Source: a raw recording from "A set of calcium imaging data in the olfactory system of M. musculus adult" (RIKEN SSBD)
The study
In vivo two-photon GCaMP imaging of sensory neurons, their axon terminals in olfactory bulb glomeruli, and mitral/tufted cells in adult mice, comparing activity during nasal airflow (natural breathing, artificial sniffing or continuous flow) and during odors at several dilutions.

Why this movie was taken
It is one of many odor recordings, not chosen for what it shows, so it may be uneventful. The mouse is tracheotomized, with artificial sniffing at one cycle per 0.6 s (inferred). Mitral/tufted cells, inferred to be dendrites in glomeruli, carry GCaMP3 (brighter when calcium rises). The odor is "Hex" 1:100 (hexanoic acid or hexanal; inferred from the label), given for 12 s. Onset near 55 s, hence end near 67 s, is inferred from signals in sampled trials of the series, not recorded. Both panels show the same 453 x 24 µm strip, 0.66 µm per pixel. Top: gray fluorescence. Bottom: dF/F against the 48-53 s mean (black no change, red/yellow/white increase, blue/cyan decrease), blurred 4 µm. Frames are 0.103 s apart, each the mean of 3 scans, covering 48.0-75.8 s of 81 s. No motion or bleaching correction; detector offset not subtracted.

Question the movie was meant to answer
Does fluorescence in this strip change around the odor exposure and, if so, where, when and in which direction?

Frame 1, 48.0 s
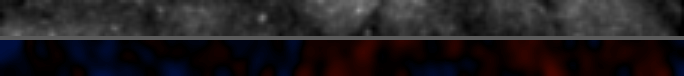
Mitral and tufted cells, the output neurons of the olfactory bulb, are at rest here, several seconds before the inferred odor onset. Each sends an apical dendrite into one glomerulus, where its tuft receives glutamate from sensory axons that all express the same odorant receptor. Periglomerular and short-axon cells inhibit those axons and tufts, so a glomerulus's output can rise or fall when odor arrives. GCaMP3 reports the calcium that enters the tufts with spikes and synaptic input. Because airflow alone can excite sensory neurons mechanically, artificial sniffing may already drive some glomeruli every 0.6 s, about six frames per cycle. The experiment asks which glomeruli hexanoic acid or hexanal adds to, or subtracts from, that background.

Resting GCaMP3 fluorescence forms broad, diffuse patches separated by darker gaps, probably the dense dendritic neuropil of several neighbouring glomeruli; the small bright spots may be dendrite segments or cell bodies. No patch stands out as active: dF/F is a faint mosaic, slightly above the mean over several brighter patches and slightly below it at the dimmer end. This could be one phase of a sniff-locked rhythm, but noise, slight movement or early bleaching would look the same in a single frame.

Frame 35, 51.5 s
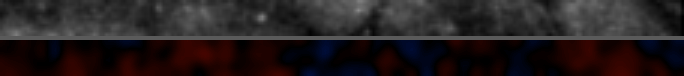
The mitral/tufted tufts remain at rest, still about 3.5 s before the inferred odor onset, and no glomerulus has switched to a sustained higher or lower calcium level. Yet part of the faint dF/F mosaic is a real rhythm: the central patch beside the dark gap and the broad patch at the end opposite the dimmer half rise and fall by about 5% every 0.6 s, the artificial sniff period. The far-end patch peaks slightly before the central one, and the neuropil between and around them barely follows.

Airflow is probably already driving these two glomeruli mechanically, as it does many glomeruli in other work (PMC13116878), and the offset in their timing argues against the whole tissue swaying together. Residual odor in the line could do the same.

Under the rhythm the dimmer half drifts from 1-3% below the mean before about 49.7 s to 1-2% above it from 50.1 s. Bleaching would only lower the signal, so slow network activity or small focal movement is likelier. An odor response must be larger and last longer than either fluctuation.

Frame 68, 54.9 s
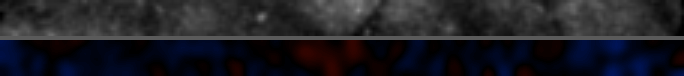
The mitral/tufted tufts still show no sustained response as the inferred odor onset arrives; two glomeruli simply keep pulsing with the sniffs. The far-end patch's rise to about 11% near 52.2 s stops at the patch border and has gone by 52.6 s. It is the tallest of a series, with peaks near 51.6, 52.2, 53.3, 54.0 and 54.6 s, and an almost absent one near 52.8 s. This is more likely variable sniff-linked drive than an isolated spontaneous burst, because tufts in one glomerulus share sensory input and are coupled electrically and by glutamate.

Near 53.7 and 54.4 s most of the strip dips 2-6% below its baseline mean, but by 54.05 s the central and far-end patches are above it again. These are mostly shared troughs of the rhythm, not lasting inhibition or bleaching.

At 54.9 s the central patch is about 3% above baseline, just after its own small pulse at 54.7 s. That is within its resting swing, so only persistence would make it the start of a response.

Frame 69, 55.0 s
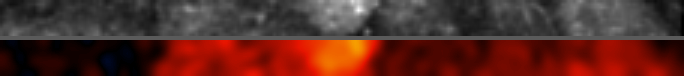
Mitral/tufted tufts across most of the strip are now activated, at the time inferred for odor onset. Within one 0.1 s frame, GCaMP3 rises about 48% in the central patch, whose response drops steeply at the dark gap. The adjoining neuropil on its other side and the broad far-end patch rise about 20%, the neuropil beyond the gap 10-15%, and the opposite end only about 2%, behind a fairly sharp boundary. The rise is several times the sniff-linked swing seen at rest. The pattern suggests glomeruli with different sensitivities or latencies.

Probably the first odor-laden sniff makes sensory axons release glutamate together, so the tufts depolarize and calcium enters. At 1:100, many receptor types could be recruited; scattered light from neighbours may add to the weaker rises. The compact bright spot in the adjoining neuropil keeps its own brightness and merely stands out less against brighter surroundings, so it gives no sign of a focal shift. Persistence or repetition with sniffing must now separate odor drive from a brief burst.

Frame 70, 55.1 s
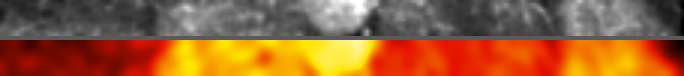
The mitral/tufted tufts are still gaining calcium, and the response now spans nearly the whole strip. The central patch remains strongest, with its fluorescence nearly doubled. The adjoining neuropil has climbed to about 70% and the far-end patch to about 60%, while the neuropil beyond the dark gap has gone from a faint to a clear rise of 35-40%. The end that was near baseline at 55.0 s now rises by about 17%, so it was late or weak rather than silent.

Differences in odor sensitivity probably explain this order: better-matched sensory axons fire earlier in the sniff and drive their tufts harder. GCaMP3's slow rise would also let fluorescence climb after a short spike burst. Scattered light could produce part of the weakest rise, although the undiminished steps at the patch borders argue for separate glomerular responses.

Fine processes and patches brighten in place around the same gaps, which makes tissue shift an unlikely main cause. Whether this outlasts one sniff is still unknown.

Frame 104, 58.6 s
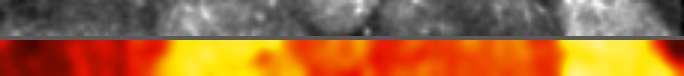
The mitral/tufted tufts respond to each sniff of odor, pulsing about every 0.6 s on top of a raised calcium level. The first pulse peaks near 55.3 s and the second, near 55.8 s, is the highest for most patches, with a clear dip between them; the same beat then continues through 58.6 s. Each inhalation probably delivers a fresh volley of sensory glutamate, and GCaMP3's decay fills in the gaps. In other mice GCaMP3 in the bulb also carries breathing-rate signal that grows during odor (PMC4429559).

Under the pulses the glomeruli settle at different levels. The central one is first and strongest only in the first sniff; averaged over a sniff, it then falls from about 115% above baseline to about 60% by 58.5 s, close to the neuropil beyond the dark gap. The adjoining neuropil (about 110%) and far-end patch (about 95%) lose much less and now lead. The central patch's sensory axons may adapt faster, or periglomerular inhibition may build there. The dim end stays about 25% up and pulses weakly, so it is not silent.

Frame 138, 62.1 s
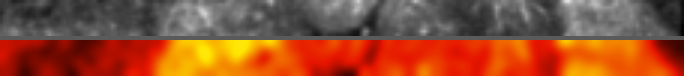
The odor response continues sniff by sniff, and every glomerulus is slowly weakening. Averaged over a sniff, the adjoining neuropil falls from about 110% to 83% above baseline, the far-end patch from 95% to 67% and the central patch from 62% to 46%. The far end's fall between 60.9 and 61.4 s is one ordinary sniff trough, from 94% to 50%; its loss is gradual. A loss shared by all patches fits adaptation of the sensory neurons, which accounts for most glomerular habituation after a longer odor in other work (PMC4585128), although falling odor supply would look similar.

The far-end patch still peaks about 0.1 s before the central one, as expected if sensory latency and inhibition differ between glomeruli.

A small rounded spot in the adjoining neuropil rises less in dF/F. It is the compact structure that was already brightest at rest, and it has since shifted by about 2 µm, so its high baseline and that shift, rather than a silent cell body, may explain the dip. The dim end stays nearly 20% up; its pulses lag the adjoining neuropil by about 0.1 s, which argues that scattered light is not its only source.

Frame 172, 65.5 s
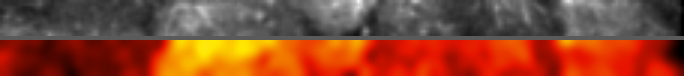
The odor drive is still on, before the inferred end near 67 s, and all glomeruli still follow each sniff. The tufts in the adjoining neuropil lead, but their sniff peaks sink from about 100% to 77% above baseline; the far-end peaks sink from 85% to 68%. Neither change comes as a step: differences between single moments mostly reflect where in the 0.6 s cycle they fall. The neuropil beyond the dark gap weakens slightly, pulsing less.

The central patch has nearly stopped declining. Its peaks stay at about 55-60% and its troughs near 23-28%, so it neither recovers nor rebounds. It lost most of its response early, and its drive now seems balanced against adaptation and local inhibition, while the other patches are still adapting.

The far-end pulse leads the central one by about 0.12 s. The dim end stays about 15% above baseline. A uniform fall in odor supply would not flatten the central response while its neighbours keep falling, although it could add to the slow decline.

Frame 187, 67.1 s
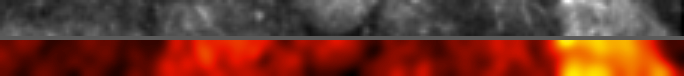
The tufts of most glomeruli lose their drive abruptly after one last pair of ordinary sniff pulses, while the far-end glomerulus starts another rise. The central patch and adjoining neuropil peak together near 66.0 and 66.6 s, as they have every 0.6 s since onset. They then fall without the next upstroke, the central patch from 58% to 15% above baseline by 67.1 s and the adjoining neuropil from 74% to 29%. The neuropil beyond the dark gap follows. This fits odor being cut off near the inferred end at 67 s, with GCaMP3 decay smoothing the fall.

The far-end patch peaks about 0.1 s earlier, near 65.8 and 66.5 s, dips at 66.8 s and then climbs back to about 61% by 67.1 s, the height of its usual pulse. That rise arrives on its normal beat, so it could be one more odor pulse there, or a response to the odor's disappearance.

Such phase differences between glomeruli probably come from sensory latency and local inhibition; tufted and mitral cells also lock to different sniff phases elsewhere (PMC7378796).

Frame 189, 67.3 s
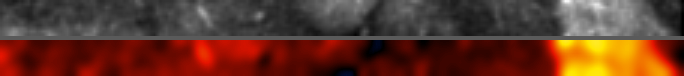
Odor drive is ending for most of these glomeruli, but the far-end glomerulus is gaining calcium. The tufts in the central patch, its adjoining neuropil and the neuropil beyond the dark gap keep sinking through 67.3 s, to about 9%, 21% and 8-10% above baseline. The adjoining neuropil falls nearly to the level of the weakest end, so their border almost disappears. At the earlier rhythm, the central and adjoining tufts should have peaked near 67.2 s. That missing pulse suggests the latest sniff carried little odor.

The far-end patch has more than doubled since its 66.8 s trough, from 28% to 67%, and is still creeping up when its pulse should be falling. Its tufts may be released from inhibition as their neighbours quiet, an off response; cells around glomeruli fire at odor offset in other work (PMC3578271), and some mitral/tufted cells respond to falling concentration (PMC6397952). Slow GCaMP3 decay would not add calcium, and the steep, stable inner border argues against scattered light. Tissue drift may exaggerate the losses slightly, since small below-baseline spots appear at the dark gap and the central patch's edge.

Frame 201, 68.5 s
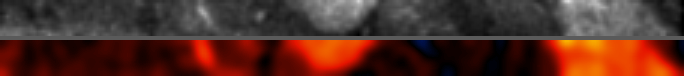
The far-end glomerulus gives a strong off response while the central one falls silent and then starts pulsing again. The far-end tufts climb to about 90% above baseline at 67.6 s, well above their last odor-driven peaks of 62-67%, pulse again to 86% at 68.2 s, and are down to 45% by 68.5 s. Release from lateral inhibition, or relief from too strong a stimulus as odor thins, could drive this; lingering odor alone should not exceed the response to the odor itself.

The central tufts sink almost to baseline at 67.5 s, then pulse to 32% at 67.8 s and 42% at 68.4 s. One skipped pulse separates this activity from the odor response, so it is probably a second, post-odor phase: residual odor or airflow drive unmasked as inhibition fades. The far-end pulses precede the central ones by about 0.2 s, a third of a cycle rather than true opposition, so simple reciprocal inhibition fits poorly.

The other neuropil quiets without pulsing, reaching baseline beyond the dark gap, although one thin process stays elevated. The same sequence occurs in three repeats of this odor, which argues against chance movement.

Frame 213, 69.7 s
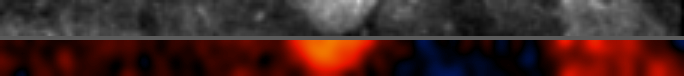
The far-end glomerulus's off response decays pulse by pulse, while the central one keeps pulsing undiminished. The central tufts peak near 69.0 and 69.6 s at about 40% above baseline, with dips near 68.7 and 69.3 s, still every 0.6 s and more than 2 s past the inferred odor end. Lingering odor or airflow drive released from inhibition could sustain them. The drops, about threefold in 0.3 s, are within GCaMP3's reach, given its reported decay of about 0.15 s from high calcium (PMC4429559). The quiet neuropil beside them hardly pulses, so movement is an unlikely main cause.

The far-end tufts peak at 64% near 68.8 s and 46% near 69.4 s, down from 86% on the sniff before, and reach about 19% in the 69.7 s trough. Each far-end pulse again comes about 0.2 s before the central one.

Beyond the dark gap, neuropil sits about 1% below baseline in places from 69.3 s, too little to call suppression. The elevated thin process fades.

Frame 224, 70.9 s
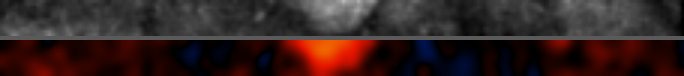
The far-end glomerulus is losing its off response in steadily shrinking pulses, while the central one keeps cycling nearly 4 s past the inferred odor end. The far-end peaks fall from 46% to 28% at 70.0 s and 19% at 70.6 s, and by 70.9 s the patch is close to baseline. Its late drive is running out, probably as inhibition and sensory input return to their resting balance.

The central tufts peak near 70.2 and 70.8 s at 30-35% and dip near 70.0 and 70.6 s to about 12%, each pulse following the far end's by about 0.2 s. The rhythm existed before odor, but at less than half this size, so the sniffs now drive this glomerulus harder than at rest. Lingering odor on sensitive receptors, or raised tuft excitability acting on ordinary airflow input, would do that.

Neuropil beyond the dark gap stays only 1-2% below baseline and does not join the pulses, which again speaks against tissue movement as their source.

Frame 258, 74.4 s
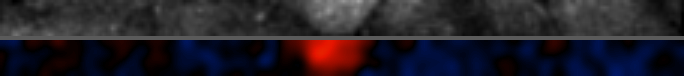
The central glomerulus now stands alone and is gradually losing its post-odor response, more than 6 s after the inferred odor end. Its tufts still pulse every 0.6 s, but the peaks shrink from about 35% above baseline at 71.4 s to 29% at 72.6 s and 18% at 74.4 s, and the troughs from 11% to about 4%. The smooth fading, with no sudden step, suggests residual odor on its most sensitive receptors washing out, or tuft excitability slowly returning to normal; GCaMP3 decay alone is far too fast to explain it. The elevated zone seems to shrink mainly because its flanks drop out first, since its width at half height narrows only slightly.

The far-end tufts give two last small pulses, near 71.2 and 71.8 s, reach baseline around 72.7 s and slip to about 5% below it by 74.4 s. Most other neuropil sits 2-4% below baseline, while the dim end stays at zero. Because this small undershoot spans several glomeruli, bleaching or focal drift now competes with post-odor suppression.

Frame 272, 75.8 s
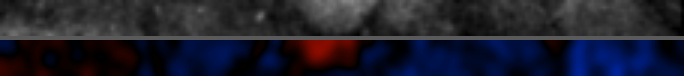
The central glomerulus is still pulsing with the sniffs, more than 8 s after the inferred odor end, but weakly. Its tufts peak at about 18% above baseline at 74.4 s, 11% at 75.0 s and 13% at 75.7 s, and return to baseline in the troughs at 74.8 and 75.4 s. Peaks and troughs have both come down since 72.6 s, so its extra drive is nearly spent and the swing is approaching the size it had before odor. The last pulses may therefore be mostly ordinary airflow drive, with a remnant of odor or raised excitability.

The far-end tufts sink to about 7% below baseline, and to 10% in the last frame, and no longer pulse clearly. Their undershoot stops sharply at the patch's inner border, while the weakest end stays at baseline. That favors glomerulus-specific post-odor suppression. Drift or bleaching, diluted in dim neuropil by detector offset, could contribute, especially to the 3-5% drop shared by the neuropil on both sides of the central patch.

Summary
Mitral and tufted cells receive odor input in glomeruli, where sensory axons of one receptor type excite their dendritic tufts and local interneurons restrain both. GCaMP3 reports the resulting calcium. From 48.0 to 54.9 s the tufts stayed near rest, although the central and far-end patches already swung about 5% with the 0.6 s sniff. At 55.0-55.1 s calcium rose across nearly the whole strip, first and strongest in the central patch. From the first sniff onward every responding patch pulsed with each sniff, peaking near 55.3-55.8 s. All patches then declined slowly, by half to two-thirds over the exposure; the central one lost most of its response early and later leveled off. Near 67 s most neuropil fell toward baseline without a further pulse. The far-end patch instead surged to about 90% above baseline at 67.6 s, above its last odor-driven peaks, and decayed in shrinking pulses by about 72 s. The central patch skipped a pulse, nearly reached baseline at 67.5 s, then pulsed again with slowly fading peaks until 75.8 s. Sensory adaptation, differing receptor sensitivity and inhibition probably explain the pattern.

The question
Yes, fluorescence changes, and the movie answers most of the question. It increases within about 0.1-0.2 s at 55.0-55.1 s in every patch, to first peaks of about 120-125% in the central patch and adjoining neuropil, 90% at the far end, 75-85% beyond the dark gap and 40% at the dim end, where scattered light may contribute. Frames at 55.1 and 65.5 s show a sustained, patch-specific rise; 67.3 s shows the far end rising while the others fall; 69.7 s shows the central and far-end patches outlasting the others; 75.8 s shows a small decrease, clearest at the far end (about 7%). Attribution to odor is fairly strong, because three other trials labeled with the same odor show the same onset, off surge and central pause and restart, but it is not complete: valve times were not recorded and there is no blank-air control. The late decrease is less certain. The far end falls 5-7% in all four trials without starting lower in later-numbered ones, which argues against lasting bleaching if the numbers follow recording order, but not against focal drift.

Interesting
1. The far-end glomerulus responded to odor ending, rising above its late odor response. Release from lateral inhibition or relief from too strong a stimulus could cause this. I am confident of the event, seen in four of four trials, but not of the mechanism. Vary exposure length and concentration, measure odor with a photoionization detector, image sensory axon terminals, and block GABA receptors locally.

2. The central glomerulus paused at odor end, then pulsed with the sniffs for more than 8 s. Its strength varied between trials. Lingering odor on sensitive receptors, or airflow drive unmasked or amplified after odor, could sustain it. I am confident it is sniff-locked calcium, because lateral movement was too small and neighbouring neuropil hardly pulsed, but not why it persists. Stop the airflow after odor, change the sniff period, and track odor clearance.

3. The far-end patch peaked before the central one by about 0.1 s during odor and about 0.2 s afterward, a third of a cycle. The two patches that pulsed most before odor were also the two that stayed active after it. Different mechanosensory or odor latencies could explain this better than reciprocal inhibition. Confidence in the timing is high, in the link moderate. Record sniff phase, compare clean-air flow with odor, and add a calcium-insensitive red reference for axial movement.

